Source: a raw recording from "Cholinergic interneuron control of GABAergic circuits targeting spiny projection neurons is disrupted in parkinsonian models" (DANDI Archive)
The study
The authors compare striatal circuits in brain slices from control mice and Parkinson's disease model mice, asking how cholinergic interneurons, which release acetylcholine, act on GABAergic interneurons that regulate spiny projection neurons.

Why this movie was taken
It is one of many repeated trials collected to measure electrically evoked acetylcholine release in the two groups. This is a Parkinson's model mouse (male C57BL/6; keywords list dopamine depletion), mouse 1 of its group, slice 3, field 3, trial 1; the session name lists no drug. A live 280 µm sagittal slice is imaged by two-photon at 920 nm in striatum. GRAB-ACh3.0, a membrane sensor, brightens when it binds extracellular acetylcholine. Left: fluorescence, fixed contrast. Right: dF/F against the 3 s before the pulse, -20% (black) to +150% (white). The field is a disc 50 µm across (0.13 µm raw pixels, enlarged 3x); the corners and central dot are unscanned. 240 frames span 0 to 12.28 s, about 0.05 s apart; one pulse from a bipolar electrode outside the field is logged at 4.95 s (about frame 97). Frames are smoothed over three time points and in space, which blurs fast onsets and fine detail; flicker is photon noise. Motion and bleaching are uncorrected, and the last raw frames are left out.

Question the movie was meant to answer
Does the sensor signal change around the single pulse, and if so when, where, how much and for how long?

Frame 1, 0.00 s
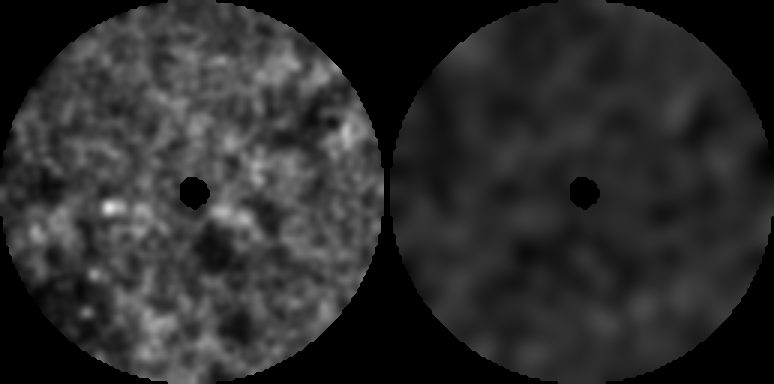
The striatal neuropil here is resting, about 5 s before the pulse, with no acetylcholine transient under way: dF/F is a nearly even 6–7% across the disc, with only weak mottling of the size photon noise gives. That small uniform offset probably means the sensor starts slightly brighter than in the later reference window, not that acetylcholine is being released. GRAB-ACh3.0, a muscarinic M3 receptor fused to a fluorescent protein, sits on cell membranes and gives the neuropil its fine, grainy fluorescence. Sensor-poor gaps a few micrometres across are probably cell bodies, large processes, fibre bundles or capillaries, and the few brightest spots may be sensor-rich membrane or autofluorescent material.

From other work, cholinergic interneurons are only 1–2% of striatal neurons, but their dense axons reach most of the tissue and many fire spontaneously, even in slices, at roughly 3–10 Hz [PMC8878708]. Released acetylcholine excites certain GABAergic interneurons through nicotinic receptors, and these in turn inhibit spiny projection neurons. Acetylcholinesterase clears it quickly, and muscarinic autoreceptors restrain release. Dopamine normally restrains it too through D2 receptors, a brake that should be weakened in this Parkinson's model.

The pulse should fire cholinergic axons nearly together, so the sensor would report evoked release against clearance. Because dF/F is set relative to the last 3 s before the pulse, it cannot reveal the level of tonic acetylcholine already present.

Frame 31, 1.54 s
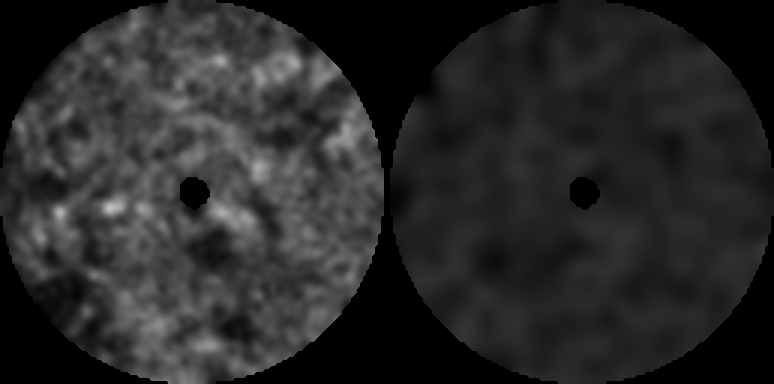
The striatal neuropil stays at rest, with no spontaneous acetylcholine transient large enough to stand out. GRAB-ACh3.0 shows only faint patches that change place from frame to frame, as photon noise does, rather than rising and decaying at one site. The bright spots and sensor-poor gaps keep their positions to within about 0.1 µm, so the tissue is steady in the focal plane.

Across the whole disc, though, the sensor dims smoothly, from about +7% at the start to about +3% by 1.54 s relative to the reference window that begins near 1.95 s. Bleaching under the laser is the likeliest cause, because the loss is the same in the middle and at the rim. A slow fall in tonic acetylcholine would look similar and cannot be excluded from this trace alone.

The lack of events does not mean cholinergic axons are silent. Unsynchronised firing, if present, would probably release small amounts that acetylcholinesterase clears quickly, giving a steady tone or events below the noise.

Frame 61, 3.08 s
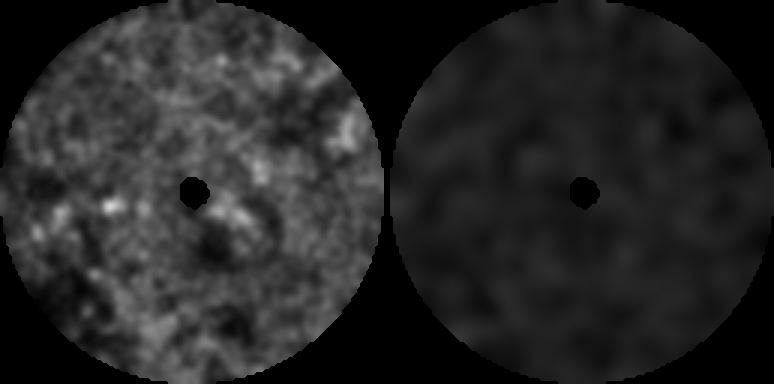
The striatal neuropil is still at rest, with no acetylcholine release event that stands out from noise. GRAB-ACh3.0 shows a few faintly raised patches near one edge of the field, at 1.80, 2.06 and 2.57 s, but each is in a different place, and none exceeds about four times the local noise. A sizeable local release should hold its place while acetylcholine is cleared and leaves the sensor, so these patches fit photon noise better, with the dim edge probably exaggerating it.

From about 1.95 s the frames belong to the reference window, so their average dF/F is zero by construction. Within it the whole field still drifts down, from about +2% to slightly below zero by 3.08 s, more slowly than in the first second. A smooth, decelerating loss shared by middle and rim is what bleaching gives. The bright spots and sensor-poor gaps hold their positions. Apart from this drift sensor occupancy looks steady, so ongoing release and acetylcholinesterase clearance are probably in balance, giving a stable starting point for the pulse.

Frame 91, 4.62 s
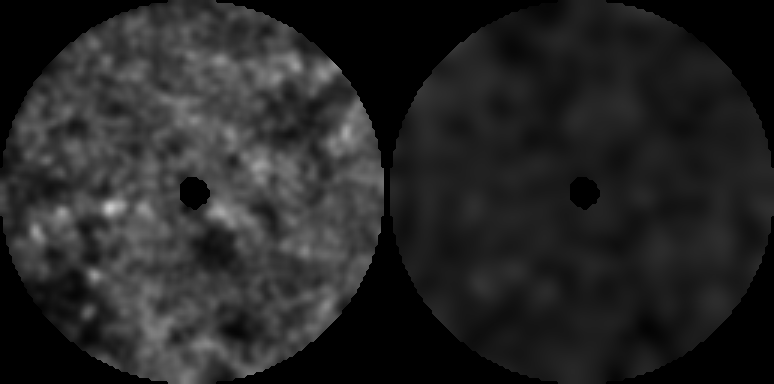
The striatal neuropil reaches the last third of a second before the pulse still at rest, with no synchronised acetylcholine release visible. GRAB-ACh3.0 dF/F stays within about 2% of zero as a field average, drifting down by about one point over this interval. The few faintly raised patches at 4.62 s are no stronger than those that came and went earlier, so they do not count as release. The bright spots and sensor-poor gaps hold their places, so a rise after the pulse could not easily be blamed on tissue drift already under way.

This quiet also bears on how ready the terminals are. In other work, acetylcholine acting on muscarinic M2/M4 autoreceptors inhibits the presynaptic calcium channels that drive its own release [PMC6587740]. No strong release event shows here, so the cholinergic axons probably meet the pulse without recent feedback of that kind, although ongoing spontaneous firing, which this signal cannot resolve, could still hold release partly down.

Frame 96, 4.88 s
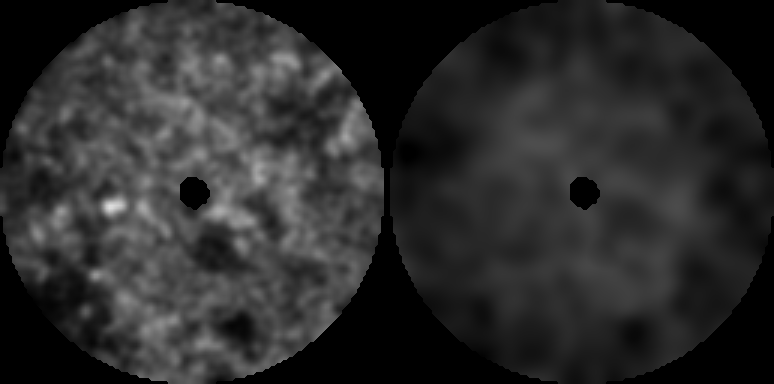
The cholinergic axons have probably just been fired by the pulse, and this is the first trace of the acetylcholine they release. GRAB-ACh3.0 stays at baseline through 4.83 s, then at 4.88 s rises by very roughly 20% across the middle of the field at once, well beyond the earlier flicker. Bright membrane spots and sensor-poor gaps do not shift, so movement is an unlikely cause.

The rise seems to precede the pulse at 4.95 s, but three-point smoothing mixes in the next raw frame, which probably spans it; this is not anticipatory release. That dilution also means the true initial rise is probably larger.

A broad, near-simultaneous rise fits many release sites firing together better than acetylcholine spreading from one terminal. The still-dim rim may not mark weaker release: if the disc is scanned in a spiral from the outside inward, the rim was sampled before the pulse. Later frames should show whether the rim catches up and whether the signal lasts, as sensor binding should and a brief electrical artefact should not.

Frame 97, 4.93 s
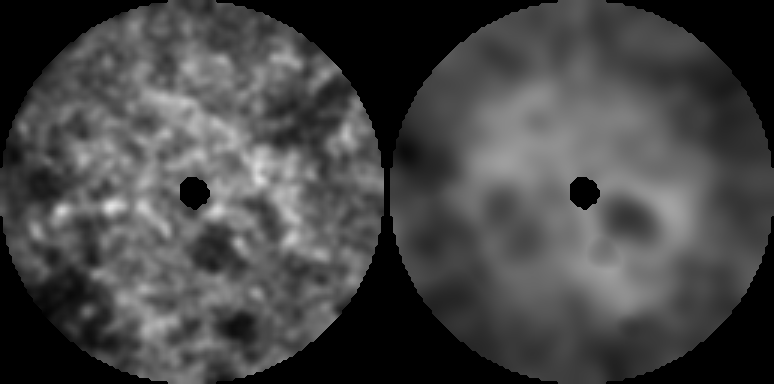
The cholinergic axons have now released acetylcholine across the field, and GRAB-ACh3.0 occupancy is climbing steeply: dF/F across the middle goes from about 16% to about 60% in one frame. Because smoothing spreads each raw frame over three, this growth means the signal continued into a second raw frame, which argues against a momentary electrical artefact. No wave crosses the tissue from one source, so many release sites were probably recruited together.

The rim is now rising too, to about 20%, as expected if the scan passed it before the pulse; weaker release there is not yet excluded.

A few pockets several micrometres wide lag near 20–30%. Two of them, one beside the centre, overlap bright baseline spots rather than the nearby sensor-poor gap, which has already reached about 60%. Those spots may therefore hold autofluorescent material or internal sensor that extracellular acetylcholine cannot reach, rather than sensor-rich membrane. Locally sparse release is a less likely alternative.

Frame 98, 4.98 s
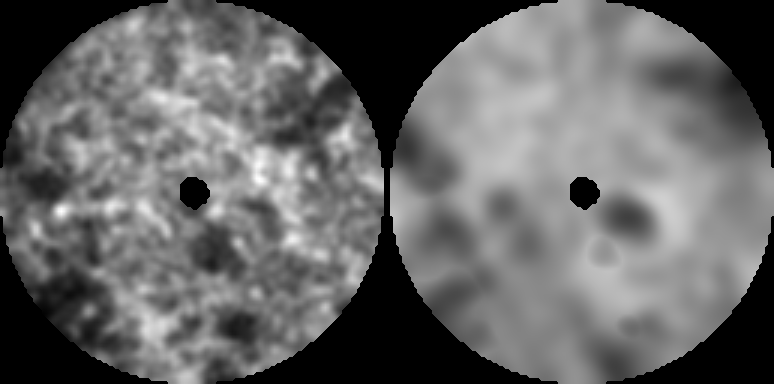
Acetylcholine released by the pulse has now reached sensor throughout the field. GRAB-ACh3.0 dF/F across most of the rim jumps from about 20% to about 65–70%, while the middle climbs from about 60% to nearly 90%. This catch-up supports scan order, rather than weaker release, as the reason most of the rim lagged. The broadly shared rise fits dense cholinergic axons releasing at many sites together; in other work a bipolar pulse recruits cholinergic interneurons over roughly 200 µm [PMC10611775], far more than this 50 µm disc. The rise may outlast release itself if the sensor responds slowly.

Several pockets remain low, with the one beside the centre still near 30% and now sharply bounded, so they look weakly responsive rather than merely late. One at the upper-right rim scarcely responds at all. Pockets at the left and upper-right rim partly overlap sensor-poor gaps, probably somata or fibre bundles with little responsive membrane; those over bright baseline spots still fit fluorescence that acetylcholine cannot change. Locally weaker release remains possible.

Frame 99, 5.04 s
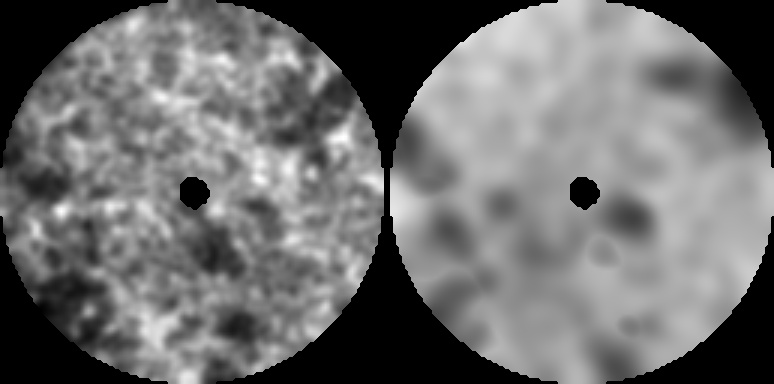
The acetylcholine response is at its peak: binding and clearance now seem roughly balanced, with GRAB-ACh3.0 dF/F in the middle just past its maximum of nearly 90%, at about 85%, while the rim has caught up to about 90%. This is probably the first frame whose three-point average excludes pre-pulse data, so the levelling suggests that most of the rise was complete within about 0.1 s, and probably within one raw frame. A plateau does not show continuing release, because bound sensor can stay bright after free acetylcholine falls.

The rim is uneven, about 110% along the upper edge but 60–80% along parts of the sides. Its weak pockets and dim baseline contribute, so this is weak evidence for stronger release anywhere.

The pocket beside the centre is still near 30%, which argues further against a merely late response. A nearby sensor-poor gap nevertheless reaches roughly 80%, so little sensor alone does not produce a low dF/F; the weak pockets more likely contain a large share of fluorescence that acetylcholine cannot change, although shielded membrane remains possible.

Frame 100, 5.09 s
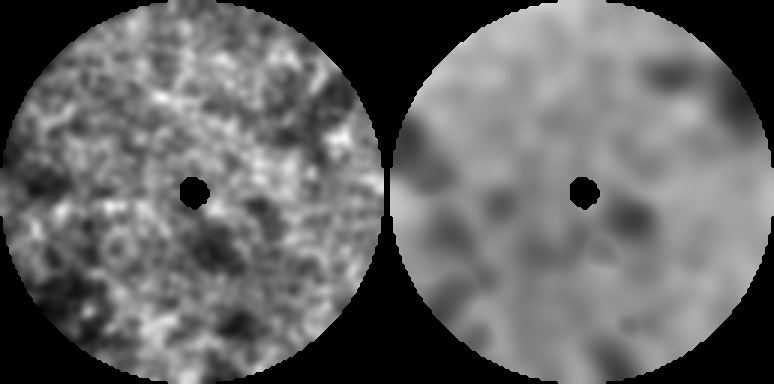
Acetylcholine clearance now outweighs release, and the response has turned from rise to decay within about 0.15 s of the pulse. GRAB-ACh3.0 dF/F in the middle drops from about 85% to about 70%, and the rim slips from about 90% to 80%. A drop shared by the whole field exceeds local photon flicker, and the bright spots and sensor-poor gaps stay in place, so movement is unlikely.

Free acetylcholine has probably been falling for longer than this, since the sensor must release it before dimming. Acetylcholinesterase throughout the neuropil is the likely main cause: the decline is nearly simultaneous, with no front retreating across the tissue, and in other striatal slices inhibiting the enzyme tripled the area under this sensor's evoked signal [PMC13449880]. Diffusion may contribute. The early turn argues against strong sustained release after the single pulse, but smaller, later release could be hidden beneath the decay.

The weak pockets barely change, the one beside the centre staying near 25–30%, as expected if little of their fluorescence responds to acetylcholine.

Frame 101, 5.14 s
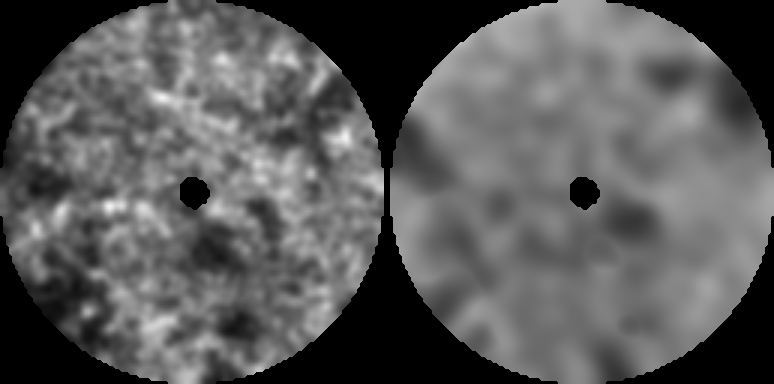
Acetylcholine clearance continues to outpace any remaining release. GRAB-ACh3.0 dF/F in the middle falls from about 70% to just under 60%, and most of the rim also drops, by about 10–15 percentage points. A second successive, field-wide fall confirms that the turn at 5.09 s was the start of decay rather than noise.

The dimming is broadly shared, with no front or lasting hot spot. That fits acetylcholinesterase acting throughout the neuropil better than acetylcholine draining toward one edge. The fall probably lags behind free acetylcholine because the sensor must also unbind, so its speed gives only a slow limit on clearance. Nicotinic drive to GABAergic interneurons may therefore be briefer than this signal, although no interneuron response is measured here.

The pocket beside the centre stays near 20%, so its contrast shrinks mainly because the responsive neuropil around it is dimming. Whether dopamine depletion alters this decay cannot be judged from this trial alone.

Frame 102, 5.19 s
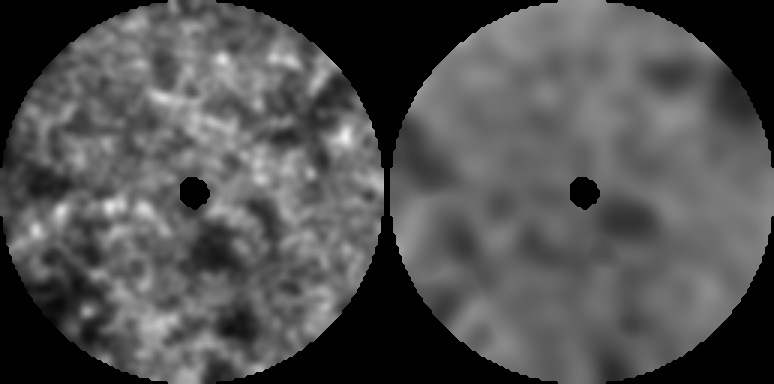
Acetylcholine occupancy of the sensor is still falling, with no sign of a second release phase. GRAB-ACh3.0 dF/F in the middle drops from just under 60% to about 47%, and most of the rim goes from about 67% to 55%. The middle is now a little above half its peak of nearly 90%, only some 0.15 s after it levelled. The last three steps are of similar size, so the decay shows no clear slowing yet.

The fall remains broadly shared, consistent with hydrolysis by acetylcholinesterase throughout the neuropil. At this speed the free transmitter has probably been cleared faster still, because unbinding from the sensor adds its own delay.

Patchiness at the few-micrometre scale is near the noise and does not identify slower-clearing sites. The pocket beside the centre, near 15–20%, still fits a small responsive signal diluted by unresponsive fluorescence.

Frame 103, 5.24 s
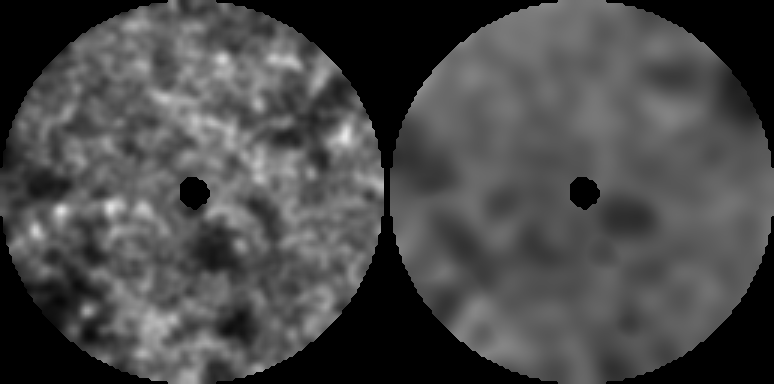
Sensor-bound acetylcholine continues to fall, and the middle has now passed below half its peak of nearly 90%, roughly 0.2 s after it levelled. GRAB-ACh3.0 dF/F there drops from about 47% to 38%, and much of the rim falls from about 55% to 43%.

The last step is slightly smaller than those before it, and the middle has lost nearly a fifth of its remaining signal in each of the last three. A constant fractional loss would suggest first-order decay with a time constant of about 0.25 s at this stage. Acetylcholinesterase working well below saturation could produce this, but so could acetylcholine leaving the sensor after the free transmitter has gone; this trace cannot tell which step sets the pace.

The pocket beside the centre also dims slightly, to about 10–15%, so it probably carries a diluted version of the same response. No site rebounds clearly, so a second release phase remains unsupported.

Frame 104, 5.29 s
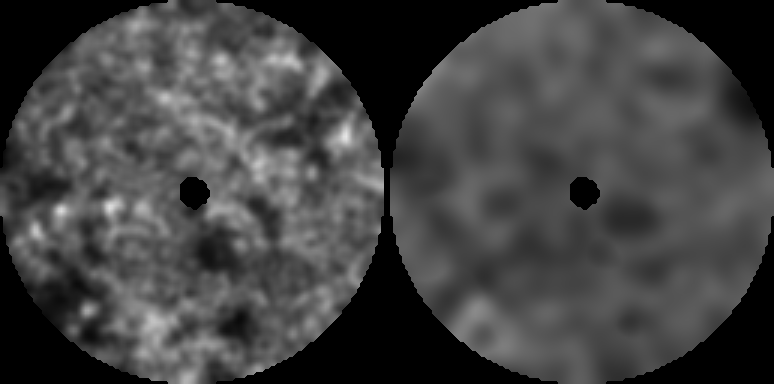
Acetylcholine is still leaving the sensor across the whole field, and the middle is now down to about a third of its peak, roughly 0.25 s after levelling. GRAB-ACh3.0 dF/F there goes from about 38% to 30%, and much of the rim from about 43% to 36%. The steps are shrinking as the signal does, which is compatible with first-order decay, although noise and three-point smoothing prevent a firm fit.

A small patch near the lower-left rim stays brighter, near 60%. Slower clearance or denser release there is possible, but it lies beside sensor-poor gaps, where low baseline fluorescence exaggerates dF/F noise, so it needs to persist before it means anything. A newly dim patch beside the centre is likewise no larger than local flicker.

The established weak pocket on the other side of the centre, near 10%, is losing contrast as the surrounding neuropil dims. This remains consistent with diluted sensor signal rather than a separate release or clearance pattern.

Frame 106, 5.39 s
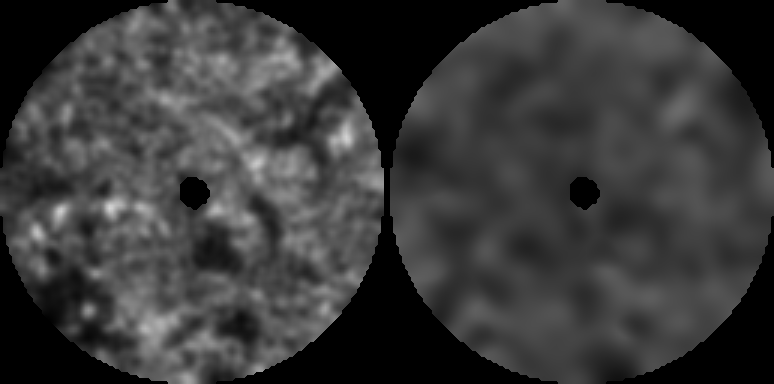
Acetylcholine continues to leave the sensor, and roughly three-quarters of the peak response in the middle is now gone, 0.35 s after it levelled. GRAB-ACh3.0 dF/F there falls from about 30% through 23% to 19%, and much of the rim from about 36% to 25%. These values still fit a time constant of about 0.25 s, with no field-wide second release phase.

Small regions now fall behind the rest. The lower-left patch drops to about 37% by 5.39 s but remains above its surroundings, and patches right of the centre and toward the lower-right rim hold near 35–40% while the neuropil between them keeps dimming. Slower clearance or continued local release could do this, but neighbouring frames share raw data, so the difference needs to last longer. The weak pocket beside the centre, near 10%, now barely stands out.

In other work, cholinergic interneurons can pause after synchronous activation. If that lowered tonic acetylcholine enough, dF/F might dip below baseline, but no such undershoot is visible yet.

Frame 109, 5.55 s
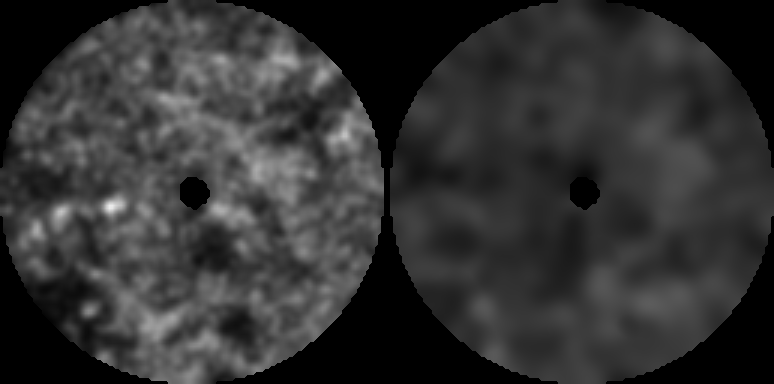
Acetylcholine clearance now slows: most neuropil has lost over four-fifths of its peak response about 0.5 s after levelling, but the decline no longer follows one exponential. GRAB-ACh3.0 dF/F in the middle falls from about 19% to 12–13%, and much of the rim from about 25% to 13%. The whole field loses only about a tenth of its remaining signal per frame, against nearly a fifth earlier, so a slow component is emerging beneath the fast decay.

It is strongest on one side of the field, away from the sensor-poor left edge. A patch right of the centre, about 14 µm long, and a broader one toward the lower-right rim, almost 20 µm long, stay near 30–40% from 5.45 to 5.55 s without falling. A standstill lasting several frames is hard to blame on smoothing or noise. Continued release from a few axon branches fits it better than slow clearance alone, because local clearance that slow would also have delayed these sites' earlier, normal fall.

A small spot against the unscanned centre dips below baseline at 5.55 s. A pause of cholinergic interneurons should lower acetylcholine more widely, so edge noise is likelier.

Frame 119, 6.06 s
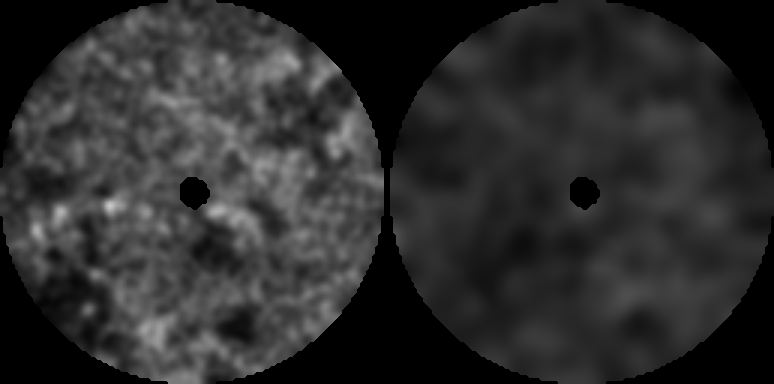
A few sites have probably released more acetylcholine after the pulse response had largely decayed. Toward the lower-right rim, GRAB-ACh3.0 dF/F stops falling near 30% and climbs again, one focus peaking just under 50% at about 5.75–5.81 s and its neighbour, about 5 µm away, a frame or two later at about 45%. Together they span some 13 µm of ordinary neuropil. A renewed rise cannot come from slow clearance alone, it stands about ten times above local noise, and the landmarks move by less than 0.2 µm. Both foci are falling by 5.96–6.06 s.

Elsewhere clearance is slow and incomplete. The middle hovers near 10% from 5.60 to 6.01 s, and the field as a whole only slides from about 13% to 8%, more on the lower-right side than on the left, so acetylcholine is still above its pre-pulse level 1 s after the peak. Lingering low-level release, slow clearance or slow unbinding of the sensor could each sustain this tail.

There is no field-wide undershoot, so any pause of cholinergic interneurons is too small or brief to see here. One trial cannot show whether the lower-right site is special.

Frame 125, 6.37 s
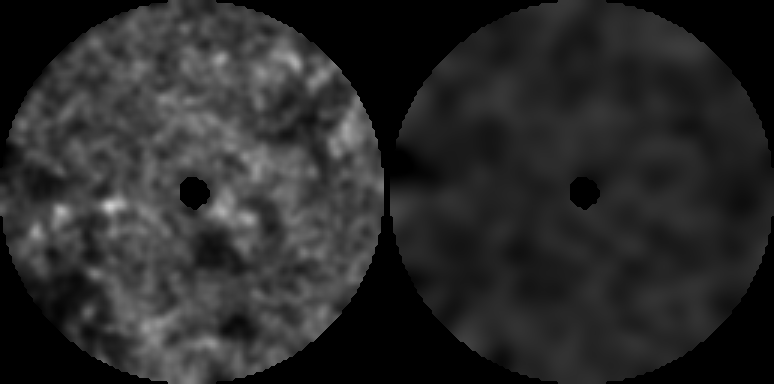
Acetylcholine is still settling toward its pre-pulse level about 1.4 s after the pulse, so clearance is slowly overtaking what remains of release. GRAB-ACh3.0 dF/F falls across the field from about 7% to 4% and in the middle from about 8% to 4%, still several points above where it stood just before the pulse. There is no second field-wide release phase and no field-wide undershoot.

The lower-right site, still near 20% at 6.11 s, sinks to about 10% by 6.37 s, and the side-to-side difference across the field largely disappears. The extra acetylcholine there was therefore temporary, as expected of a brief local release that acetylcholinesterase then cleared.

At the left rim, a small spot falls clearly below baseline at 6.32–6.37 s, beside a briefly raised spot. Such neighbouring opposite changes in a sensor-poor area suggest edge noise or a slight local shift; a pause of cholinergic interneurons should lower acetylcholine more broadly.

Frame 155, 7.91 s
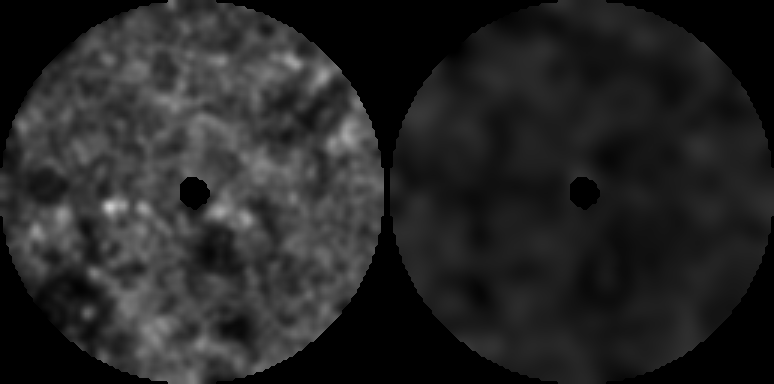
Acetylcholine across the field completes its return by about 7.4 s, and one small site releases again on its own. GRAB-ACh3.0 dF/F slides from about 4% to about −1% by 7.91 s, rejoining to within about 2 points the slow downward drift seen before the pulse, so that slightly negative level need not mean less tonic acetylcholine.

The local event lies between the centre and the upper-left rim, in ordinary neuropil away from the dim edge. A patch about 6 µm wide rises to about 25% near 6.55 s, sags, climbs to about 35% at 6.89 s, and holds near 17% until about 7.30 s before fading. Its peak is some seven to eight times the local noise, about twice any fluctuation before the pulse, and raw fluorescence rises with it, so noise is an unlikely cause. Spontaneous release from a few cholinergic varicosities fits best; the two humps and a duration of about 0.7 s suggest more than one small release rather than a single one decaying over about 0.25 s. Late release set off by the pulse remains possible, because one trial cannot separate the two.

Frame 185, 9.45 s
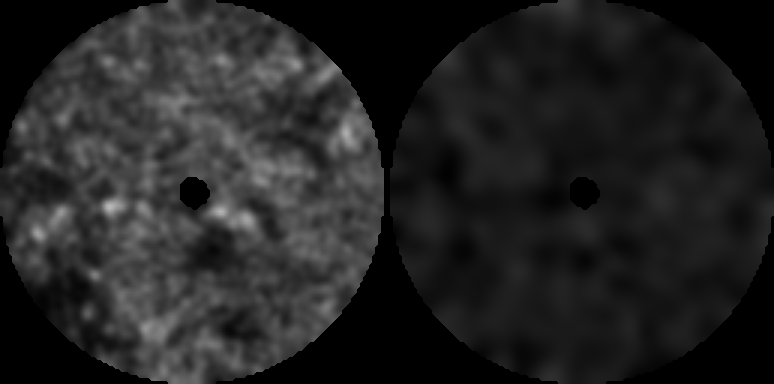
Acetylcholine stays near its pre-pulse level from 3 to 4.5 s after the pulse, with no late release phase and no clear recurrence at the 6.89 s site. The faintly raised patches at 8.43 s, toward the lower-left rim and beside the centre, are weak, below about four times the local noise, and soon gone, so they do not count as release.

The whole field drifts from about −1.5% to −4% in GRAB-ACh3.0 dF/F. This is smooth, shared by middle and rim, and follows the same decelerating curve as the dimming before the pulse, so bleaching explains it well. In other work, pauses of cholinergic interneurons usually last under a second or so, which also argues against a pause here, though a very small lasting fall in tonic release is not excluded.

A dip at 8.43 and 8.94 s beside the sensor-poor gap below the centre is too local for a pause; low baseline fluorescence there probably exaggerates noise.

